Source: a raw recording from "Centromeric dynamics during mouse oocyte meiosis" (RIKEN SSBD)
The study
The collection holds confocal time-lapses of mouse oocytes in meiosis, made to follow SUMO, PIAS ligases, Sgo2 and PP2A at centromeres, and centromeric cohesion.

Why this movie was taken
It is one of several recordings of oocytes expressing tagged SUMO1, SUMO2 or SUMO3; this one carries SUMO3 in its conjugatable (gg) form, going by the folder name. "NG" in the file name probably means the mNeonGreen tag. No drug or other treatment is stated. Left panel: fluorescence, a maximum projection of 10 planes 2.7 µm apart; green is tagged SUMO3, magenta is not named for this set but is probably H2B-mCherry (chromosomes). Right panel: transmitted light, middle plane only. Scale 0.085 µm per pixel, field 30 µm, so only part of the oocyte is in view. 64 frames, about 10 min apart, 0 to 629.9 min; 34 are missing and black. The meiotic stage at the first frame is not recorded. Whole-field jumps are probably re-centring by the microscope. Images are smoothed, gamma 0.8, with one fixed contrast per channel; bleaching is uncorrected, so weak signal or slow dimming needs caution. The projection hides depth. The recording was not selected for what it shows.

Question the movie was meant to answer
Where is tagged SUMO3 in the oocyte, relative to the chromosomes, and does this change over the recording?

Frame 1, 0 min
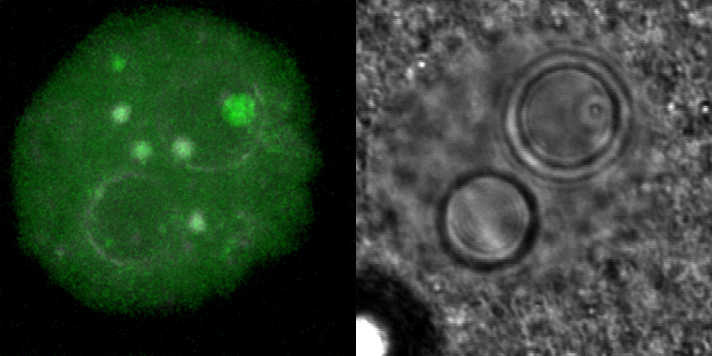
This is a fully or nearly fully grown mouse oocyte held in prophase I, its nucleus (the germinal vesicle, GV) still intact. SUMO3 is a small protein that E1, E2 and E3 enzymes, including PIAS ligases, attach to target proteins and SENP proteases remove. The gg form can be conjugated, so its tag reports both free and attached SUMO3. When CDK1 activity rises, the envelope breaks down, chromosomes condense and a spindle assembles. The movie asks where SUMO3 goes relative to chromosomes if that happens.

For now, SUMO3 is strongly concentrated in the GV, and its signal drops sharply at the nuclear boundary, so import and retention are working. The two large smooth spheres in transmitted light are nucleolus-like bodies. Thin, incomplete arcs of probable H2B-labelled chromatin line them, which suggests chromatin only partly arranged around the nucleoli. Four or so compact foci carry both markers; they are probably chromocentres, clusters of pericentromeric heterochromatin, and SUMO3 is enriched there. The brightest SUMO3 body, nearly 3 µm wide, has little chromatin signal. It overlies a small inclusion in one nucleolus-like body, but the projection cannot show whether it lies inside. It could be a SUMO-rich nuclear body, conjugates or stored protein.

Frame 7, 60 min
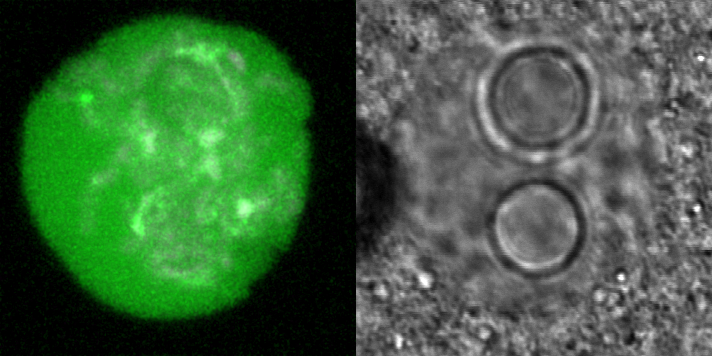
The oocyte is still in prophase I, but its chromatin seems to be reorganising inside the intact GV. SUMO3 remains sharply confined and both nucleolus-like bodies persist, so the envelope has not broken down. Through 40 min, chromatin mostly forms compact chromocentres and thin perinucleolar arcs; by 60 min, irregular strands and patches carrying both markers lie around and between the nucleoli. This probably reflects early condensation before envelope breakdown, although a stronger signal would also reveal more chromatin.

Nucleoplasmic SUMO3 rises gradually, then more steeply between 40 and 60 min. Continued synthesis and import of the tagged protein could explain this; brightness alone does not show more conjugation. Meanwhile the GV outline loses its indentations and becomes rounder.

The large SUMO3 body persists at 20 min but is gone by 30 min, as is the nucleolar inclusion. Their joint loss strengthens the link between them, and suggests dispersal, though the GV also turned and the inclusion may simply have left the transmitted-light plane.

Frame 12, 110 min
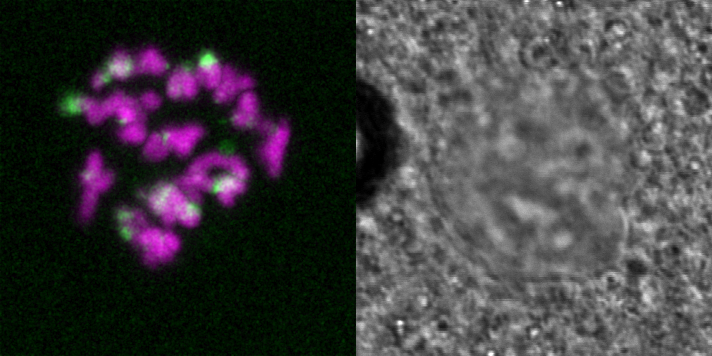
The oocyte has resumed meiosis: between 60 and 110 min its GV envelope lost its barrier function, and the cell is now in early prometaphase I. Both nucleolus-like bodies have disassembled. A smooth, organelle-poor zone still marks the former nucleus, with a thin partial border that may be envelope remnant or simply the edge of the granular cytoplasm. Chromatin has condensed into separate thick bodies, including a ring-like one, probably bivalents held by chiasmata. They remain scattered across this zone, with no alignment yet. This supports reading the 60 min strands as early condensation.

The diffuse nuclear SUMO3 has almost vanished, probably because it spread into a far larger cytoplasm; degradation need not be invoked. What stays is discrete foci on or beside chromosomes, several at their ends, where the centromeres of mouse chromosomes lie. This retained pool is probably SUMO3 conjugated to, or bound by, pericentromeric proteins, though no centromere marker confirms it. A few foci show little chromatin signal and may be separate SUMO bodies.

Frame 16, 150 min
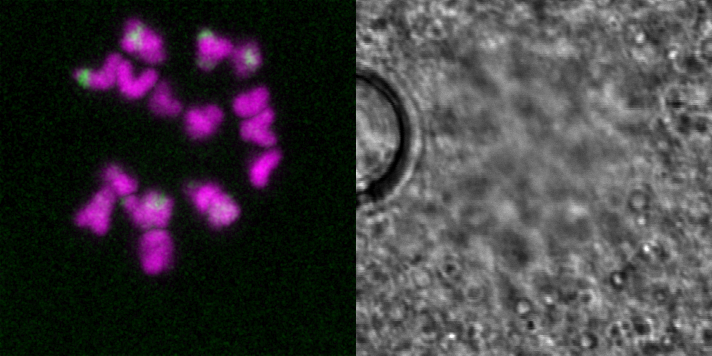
The oocyte is progressing through prometaphase I, with its bivalents compacting and moving apart. By 150 min the chromosomes are shorter, smoother and better separated, some showing V-shaped or two-lobed outlines, as expected from continued condensation. They now form an irregular, incomplete ring around a chromatin-poor centre instead of being scattered throughout the former nuclear zone. In other mouse oocytes, microtubules assembling centrally after envelope breakdown push chromosomes outward; that probably happens here, but microtubules are unlabelled. No metaphase plate has formed. The thin partial border has gone and the clear zone now grades into granular cytoplasm, consistent with envelope remnants dispersing and cytoplasm mixing in.

SUMO3 at the chromosomes has become weaker and sparser. The remaining foci lie on chromosomes, some at their ends, while the separate chromatin-poor foci are no longer seen. SENP-mediated deconjugation or loss of bound SUMO3 could explain this, though bleaching may contribute. Many chromosomes have no detectable focus, so SUMO3 does not mark all centromeres equally at this stage.

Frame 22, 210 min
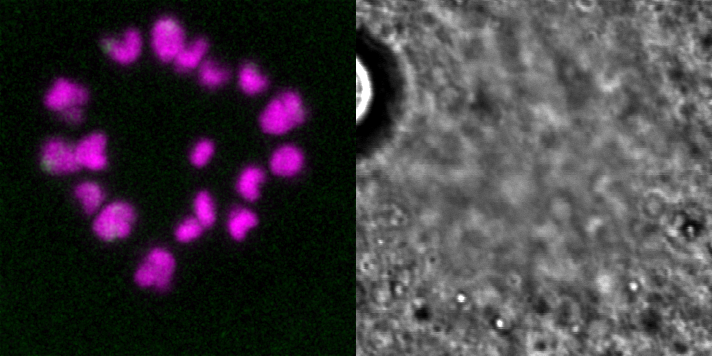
The oocyte is still in prometaphase I, and its bivalents have spread into a wider, more complete ring around a largely chromatin-free centre. About 18 bodies can be distinguished, close to the 20 bivalents expected in mouse, and many are now compact, though a few keep V-shaped or two-lobed outlines. This resembles the prometaphase belt described in other mouse oocytes, where chromosomes gather around the middle of a growing spindle before biorienting. Here we are probably looking along the spindle axis, with the microtubules unlabelled. One small bivalent appears inside the ring, but it could lie above or below it. No edge-on metaphase plate is visible.

Chromosomal SUMO3 has declined further, to less than half its level at 150 min, while chromatin stays equally bright. The strong foci are gone, but faint compact patches remain on roughly half of the bivalents, including several at an edge or tip, while the small bivalents inside and along one side of the ring have little or none. Continued deconjugation or dissociation would fit, but bleaching or foci dropping below detection could contribute, so complete loss from centromeres cannot be claimed.

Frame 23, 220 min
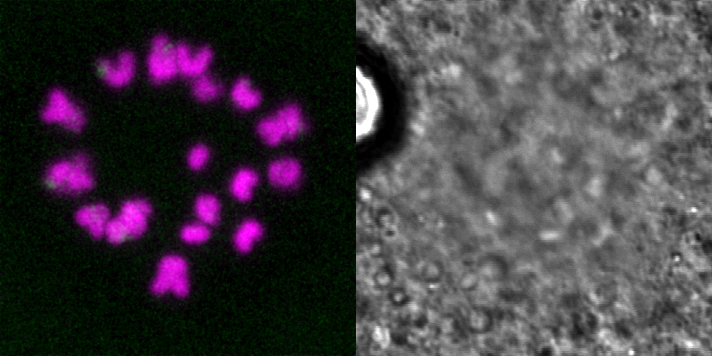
The oocyte remains in prometaphase I, its bivalents still holding an open ring roughly the same size as before, with no sign of collapse into an edge-on plate. They shift only slightly relative to one another: two neighbours on one side of the ring now overlap, so about 17 bodies are distinguishable instead of 18, and the small bivalent inside the ring stays put. Such uneven movements could come from microtubules pulling individual bivalents, from a slight tilt of the ring, or both.

Several bivalents now show clearer V or two-lobed shapes, mostly with the open side facing outward, probably because they have turned enough to reveal both arms.

SUMO3 shows no clear further decline over these 10 minutes. Its most distinct patch persists at the outward tip of one V-shaped bivalent, so a small pool remains bound there. An end position suits a pericentromere, but without a centromere marker this stays a guess.

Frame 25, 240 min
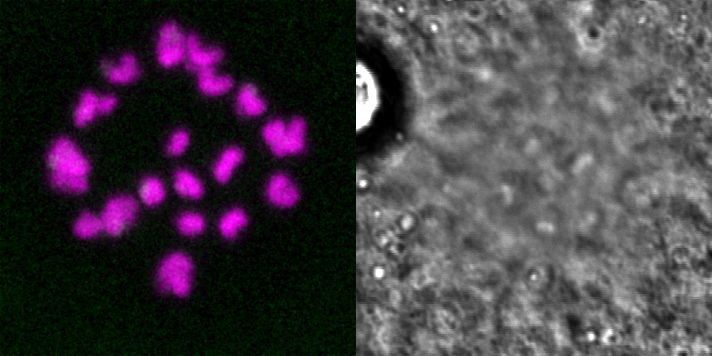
The oocyte is still in prometaphase I, but its bivalents are leaving the simple ring arrangement. By 230 min one compact bivalent has pulled inward from an overlapping pair, and it stays separate at 240 min, so about 18 bodies can again be distinguished. Five or six small bivalents now lie inside one half of the former ring, while the other half remains an open arc. In other mouse oocytes, bivalents move from the spindle surface into its interior as they acquire kinetochore attachments. That may be starting here, although tilting of the ring could add to the effect in projection. One rim mass shows a compact and a cross-shaped part at 230 min and then a broad V at 240 min, so it is more likely two overlapping bivalents shifting past each other than one bivalent turning.

SUMO3 is weak but still visible as patches on about eight bodies. The tip patch highlighted at 220 min has faded, whereas the separated bivalent keeps a patch on its outward side. Bivalent rotation, a change in depth, bleaching or SUMO3 loss could explain this difference.

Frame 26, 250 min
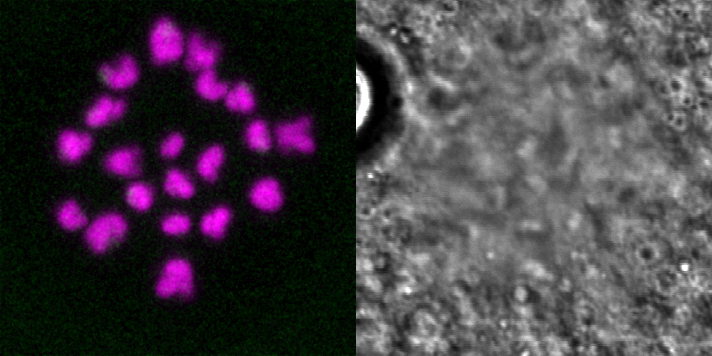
The oocyte is still in prometaphase I, and its bivalents continue to move independently of one another. The large mass on one side of the ring resolves into two bodies: one stays at the rim while the other now lies a few micrometres inward, joining the inner group. The broad V on the opposite side also separates into a compact body and a cross-shaped one. About 20 bodies are now distinguishable, matching the full mouse complement, so these splits most likely separate overlapping bivalents and are not homologs parting in anaphase.

The inward shift fits bivalents being drawn into the spindle by new microtubule attachments, though changes in depth could contribute. No edge-on plate has formed.

SUMO3 stays weak, with no clear further loss. About eight bodies keep faint patches, including the outer tip of one V-shaped bivalent, where the patch is distinct again after being dim at 240 min. That pool was therefore probably hidden by rotation or depth and not lost. Another patch stays on the previously separated inner bivalent.

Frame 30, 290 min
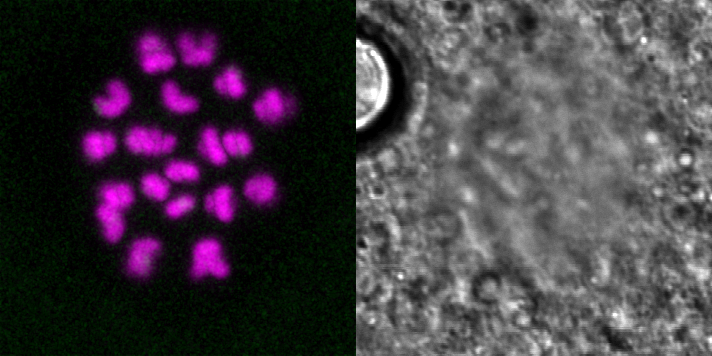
The oocyte is still in prometaphase I, but its bivalents have gathered into a tighter, more evenly filled group, so congression is probably advancing. Between 250 and 290 min the group shrank from roughly 22 by 24 µm to 18 by 21 µm. The open arc now holds inner bivalents, including a V-shaped one, and little of the chromatin-free centre remains. If we are looking along the spindle axis, this would be a belt closing into a disc as kinetochore attachments draw bivalents inward. Tilt or overlap at different depths could contribute, and the 40 min gap prevents tracking most bivalents individually.

About 19 bodies are distinguishable, one long enough to be two overlapping bivalents. Many keep V-shaped or two-lobed outlines and point in different directions; no separation into two sets suggests anaphase.

SUMO3 remains weak but has not fallen further. Faint patches persist at the outward tip of a V-shaped bivalent and on perhaps half of the others, the most distinct on a small bivalent now inside the group, with no clear recovery at centromeres.

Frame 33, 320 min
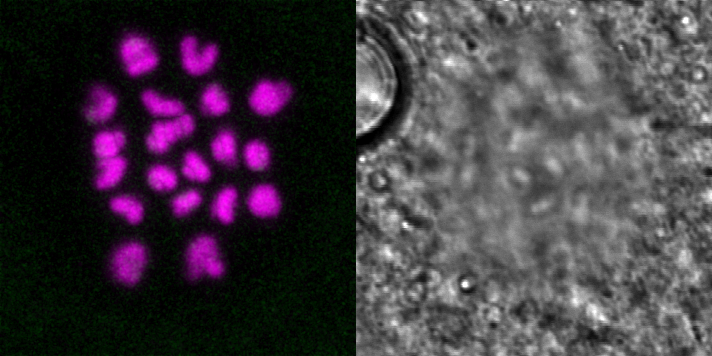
The oocyte is probably still in prometaphase I, and its bivalents have stopped closing in: the group keeps its size, about 18 by 21 µm, while individual bivalents go on shifting. By 300 min the long body has resolved into two bivalents, confirming that it was an overlap and bringing the count to 20; they overlap again at 320 min. A touching pair at the rim also parts, and one partner ends up beside a different neighbour while the other lies slightly inward. With no matched sets separating, these are probably local adjustments as microtubules pull on individual kinetochores.

Small, compact bivalents tend to occupy the centre and larger ones the rim. At 320 min three central bivalents show as oval shapes in the middle transmitted-light plane, so those lie near that depth; whether all do, as in a flat plate, is unclear, and an end-on metaphase plate could look similar.

SUMO3 remains weak, as faint patches on several bivalents; one persists at the outer side of the same rim bivalent, now less openly V-shaped.

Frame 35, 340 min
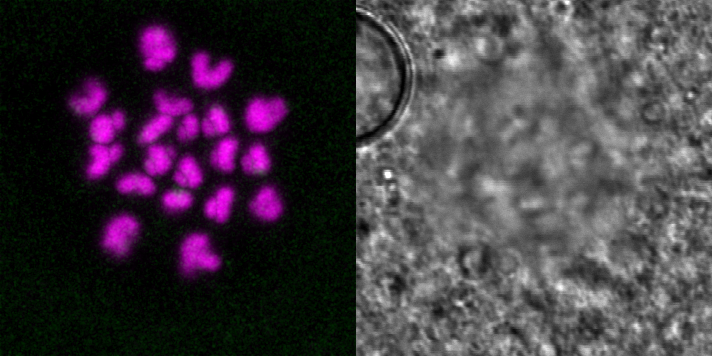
The oocyte shows no anaphase and is probably still in prometaphase I, with its bivalents making local adjustments while the group keeps its overall size. The overlapping central pair separates by 340 min into a rod-like and a small compact bivalent, restoring the count to 20. The inner bivalents sit closer together, while several large ones remain outlying around the rim, as expected if inner and outer bivalents experience different spindle forces. Most rim bivalents also drift the same way around the group's centre, by roughly 8° in 20 min, so part of the motion is shared; slow turning of the spindle or of the oocyte could cause it. Several compact bivalents now show a cleft or a two- or three-lobed outline, probably because rotation has exposed their homologs or arms.

SUMO3 is easier to detect on a few bivalents, but its mean level over the chromosomes is unchanged. At 330 and 340 min a patch persists along one edge of a small bivalent near the centre, and another lies at the end of a rim bivalent. Rotation or a change in depth has probably revealed an existing pool; local accumulation cannot be excluded.

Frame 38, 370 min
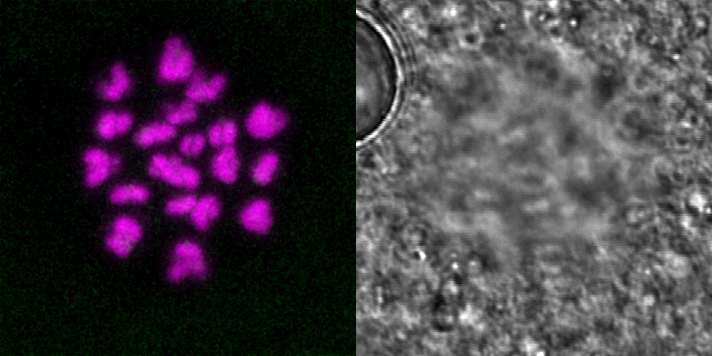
The oocyte shows no anaphase and is probably still in prometaphase I, and its bivalents keep adjusting within a nearly stable group; any further closing-in is slight. Two outlying rim bivalents on one side lie roughly 1–2 µm further inward than at 340 min, including the open V, which now almost touches an inner neighbour. Two central bivalents have come together into one elongated mass, so 19 bodies are visible. That mass is best read as an overlap, keeping the complement at 20.

Two small inner bivalents now show two parallel lobes with a cleft between them. They have probably rotated to expose paired homologs or arms; the lobes still touch, consistent with intact cohesion. Such turning and short drifts fit continuing microtubule forces on kinetochores. The slow shared turn around the group's centre also continues, by about 5°, although the 30 min gap hides the paths.

SUMO3 over the chromosomes keeps the same low mean level. The patch on the small inner bivalent has faded, while a weak one remains at the end of a rim bivalent, so single patches come and go without an overall change, as rotation or depth would produce.

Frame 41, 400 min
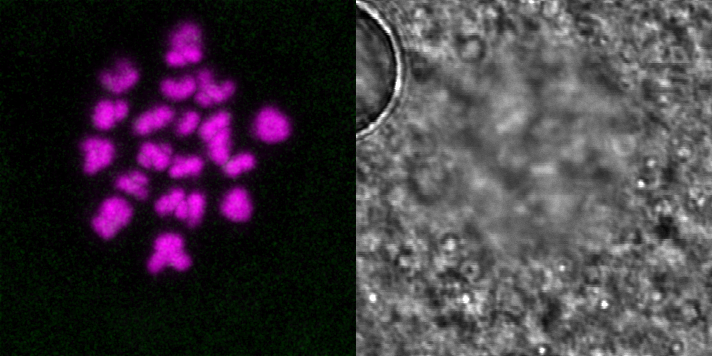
The oocyte still shows no anaphase, and its bivalents go on exchanging positions within a group of nearly constant size, about 18 by 21 µm. The elongated central mass has parted into two bivalents by 400 min, confirming an overlap, while two neighbours that touched at 380 min now form a new elongated mass. The complement can still be read as 20. One small rim bivalent has moved roughly 1.5 µm inward, while the large one nearby has become more isolated. Such opposed movements fit microtubules acting on each bivalent separately, although tilt could add to them. Beneath them, the rim bivalents turn together by about 5° between 380 and 400 min, so the group also moves partly as a unit.

Two inner bivalents appear as oval shapes in the middle transmitted-light plane, again placing part of the group near one depth. Late prometaphase or a metaphase I plate seen end-on could both look like this.

SUMO3 remains weak. A faint patch lies at the inner end of the rim bivalent that moved inward, with no general recovery at chromosome ends.

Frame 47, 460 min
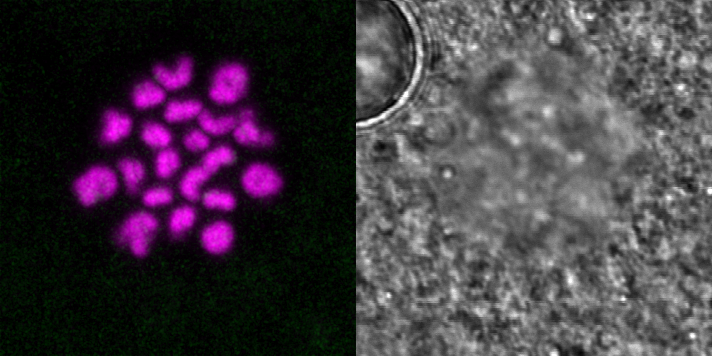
The oocyte still shows no anaphase, but its bivalents now behave more like one connected assembly. The rim bivalents, which can be matched by shape and neighbours, have nearly all turned the same way around the group's centre between 410 and 460 min, by roughly 10–35°. The whole spindle has probably rotated about its long axis, although rolling of the oocyte is possible and the 50 min gap hides the path.

The two most outlying bivalents also lie closer in, so the group has become rounder, from about 18 by 21 µm to 18 by 17 µm. A rounder, evenly filled group turning together favours a late-prometaphase or metaphase I plate seen end-on, though depth is hidden. Counting one elongated inner mass as two bivalents, 20 remain, with no sign that homologs have separated.

SUMO3 stays near detection: a faint patch probably persists at the inner end of the bivalent noted at 400 min, and another lies at the tip of an inner bivalent.

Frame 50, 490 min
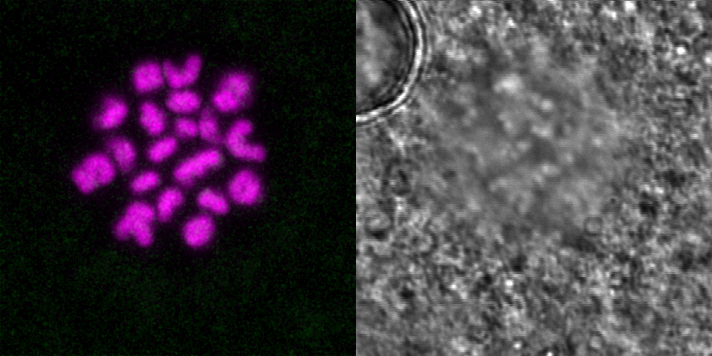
The oocyte still shows no anaphase, and its bivalents continue to settle into a compact, connected assembly. The group has tightened slightly to about 16 by 16 µm, and the rim bivalents have all turned the same way around its centre, by roughly 2–13°. Neighbours mostly keep their order, which supports an end-on metaphase I plate, or one nearly formed, turning with its spindle. The unequal angles suggest some local sliding or tilt as well.

Single bivalents also reorient: a three-lobed one at the rim has become an open C, and three rim bivalents now have their open sides facing outward. Their arms probably extend away from the spindle while kinetochores are held inside it. The elongated inner mass is shorter and smoother; read as two overlapping bivalents, it keeps the count at 20. About 6–7 hours after envelope breakdown, this is not an obvious delay.

SUMO3 stays near detection, with a faint patch persisting at one tip of that inner mass.

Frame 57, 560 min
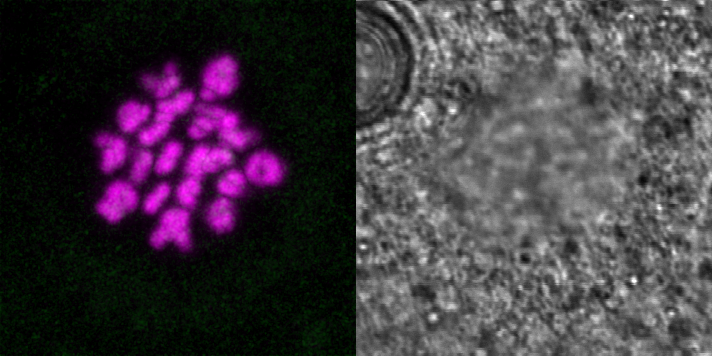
The oocyte still shows no clear anaphase, and its assembly of bivalents has turned as a unit while probably tilting away from an end-on view. Rim bivalents mostly keep their order and turn around the centre by roughly 20° since 490 min, most of it after 530 min. This is the opposite direction to the turn between 410 and 490 min, so the group swings back and forth instead of turning steadily. Different rim bivalents dim and recover from one time to the next, suggesting that they change depth. By 560 min several inner bivalents look rod-like and roughly parallel, as expected if an oblique view reveals bivalents stretched toward opposite poles.

The group stays near 16–17 µm across, so any tilt is moderate. Several inner bivalents now overlap in chains, making the count uncertain, though 20 remains plausible. A start of homolog separation cannot be excluded, but no two sets are resolved. One rim bivalent shows a ring with a hole, consistent with homologs still joined by chiasmata.

SUMO3 over the chromosomes has risen, nearly doubling between 490 and 560 min while chromatin brightness is unchanged. The signal now covers most bivalents as a weak, uneven coat and is not restricted to end foci. Bleaching cannot produce a rise, so more SUMO3 is probably being bound or conjugated on chromosomes before anaphase.

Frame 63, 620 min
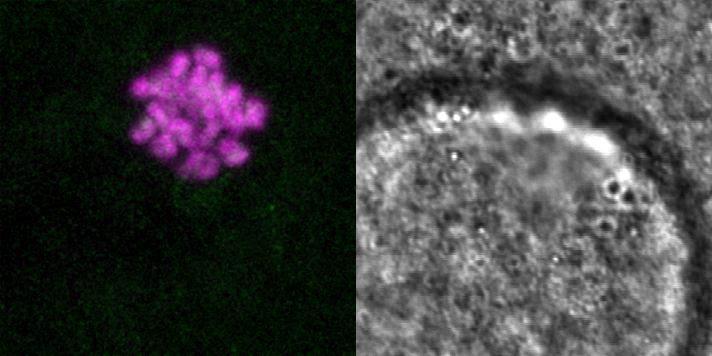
The oocyte has most likely entered anaphase I between 560 and 570 min, about 8 hours after envelope breakdown. The large bivalents, including the one that formed a closed ring, give way within 10 minutes to many smaller bodies, too many for 20 intact bivalents, so separase has probably cleaved arm cohesin and released the chiasmata. Because we look near the spindle axis, the homolog sets overlap in projection.

By 620 min the chromosomes form one tight cluster, about 12 µm wide. It may be one set of dyads or two overlapping sets. A curved cell border, part of a rounded outline about 35 µm across with granular cytoplasm on both sides, now divides the field. This suggests first polar body extrusion, although the 50 min gap hides cytokinesis.

SUMO3 over the chromosomes rises only slightly by 570 min but is about three times its 560 min level at 620 min, with chromatin no brighter. It spreads across the whole cluster, not in centromeric foci, so SUMO3 probably loads broadly onto chromosomes during or after anaphase. A separate faint but distinct patch lies beside the cluster, where there is little chromatin. In other mouse oocytes SUMO2/3 appears at the spindle midzone in telophase (PMC6721559), which is probably what this is, though microtubules are unlabelled.

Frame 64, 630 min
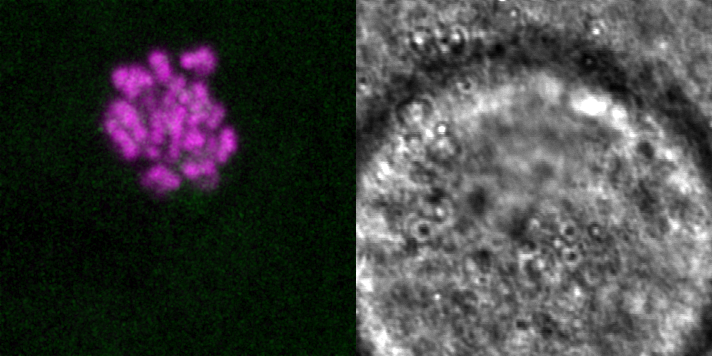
The oocyte is probably finishing its first meiotic division: the cell border now closes further round a rounded cell about 33 µm across, curving in on both sides. This strengthens the reading of a first polar body seen end-on, with oocyte cytoplasm outside it, though whether it is fully pinched off cannot be seen. Control polar bodies elsewhere are about 41–43% of oocyte diameter (PMC7341875), some 32 µm for a 75 µm oocyte, so this size would be ordinary.

The chromosome cluster overlies this rounded cell and stays about 12 µm wide, but its chromosomes are rearranging. Several at the rim stand further apart and show paired lobes, probably the sister chromatids of dyads, while the inner ones remain packed. They stay condensed and no nucleus forms, as expected when an oocyte passes from meiosis I towards meiosis II without interphase. Whether this is one set or two overlapping sets, and whether it lies in the polar body or in the oocyte behind it, remains unresolved.

SUMO3 stays clearly visible over the whole cluster, about a fifth below its 620 min level, with no clear centromeric foci. The separate patch persists as a smooth area that now partly overlaps one edge of the cluster. This supports a SUMO3 pool at the spindle midzone or forming midbody.

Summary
This oocyte left prophase arrest and probably completed meiosis I. From 0 to 60 min its intact germinal vesicle held SUMO3 at high concentration, while chromatin began reorganising. By 110 min the nuclear barrier and nucleolus-like bodies were gone, chromosomes had condensed, and most SUMO3 had probably diluted into the cytoplasm. Bivalents, presumably held by chiasmata and cohesin, formed a ring by 150–210 min, then filled its centre by about 290 min, as expected if unlabelled microtubules were capturing kinetochores. Local position exchanges followed, on top of a slow shared turn. By 460–490 min the group was compact and turned largely together, favouring a metaphase I plate, or one nearly formed, seen end-on. Between 560 and 570 min bivalents gave way to many smaller bodies, most likely anaphase I after separase cleaved arm cohesin. By 620–630 min a curved cell border and a compact cluster of condensed chromosomes suggested polar body extrusion without a return to interphase.

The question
The movie answers this partly. Tagged SUMO3 fills the germinal vesicle, with enrichment at probable chromocentres and in one chromatin-poor body (0 min). After envelope breakdown it remains as foci on or beside chromosomes, several at their ends (110 min). These weaken by 150 min and are faint patches on about half of the bivalents at 210 min. Chromosomal SUMO3 then stays low until about 490 min. It nearly doubles by 560 min, before anaphase, and roughly triples again by 620 min, spread over the chromosomes without clear centromeric foci; most of this remains at 630 min. Chromatin brightness does not rise with it, and bleaching cannot cause an increase. A separate patch beside the cluster at 620–630 min is probably spindle midzone or midbody SUMO3. Centromere identity is unproven without a marker, conjugated and free SUMO3 cannot be separated, and bleaching prevents claiming that mid-recording centromeres lack SUMO3.

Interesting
1. The large SUMO3 body and the inclusion in a nucleolus-like body both disappeared between 20 and 30 min, before envelope breakdown. A SUMO-rich compartment may disperse as meiosis resumes. Confidence is moderate in their link, low in the cause, since the nucleus turned. Test with full z-stacks, nucleolar markers, non-conjugatable SUMO3 and SUMO or CDK1 inhibitors.

2. Rim bivalents turned together around the group's centre: about 35° one way between 410 and 490 min, after a slower drift the same way from about 320 min, then about 20° back by 560 min. The spindle may swing about its long axis through motor or cortical forces. Confidence is high in the collective turn and its reversal, low in mechanism; whole-oocyte rolling is possible. Test by tracking labelled spindle poles, kinetochores and cortex in 3D, with motor or actin inhibition.

3. SUMO3 returned to chromosomes late: it rose before anaphase and was several times higher by 620 min, when a patch also appeared at the probable midzone. A sister SUMO3 oocyte shows a similar rise before anaphase, and two others show a bright SUMO3 structure between the separated chromosome sets, as reported for SUMO2/3 in mouse meiotic telophase (PMC6721559). Conjugation may increase as CDK1 activity falls, although the first rise precedes anaphase. Confidence is high in the rise, moderate in the midzone reading, low in cause. Test with non-conjugatable SUMO3, tubulin and centromere markers, and SUMO E1 or PIAS inhibition.

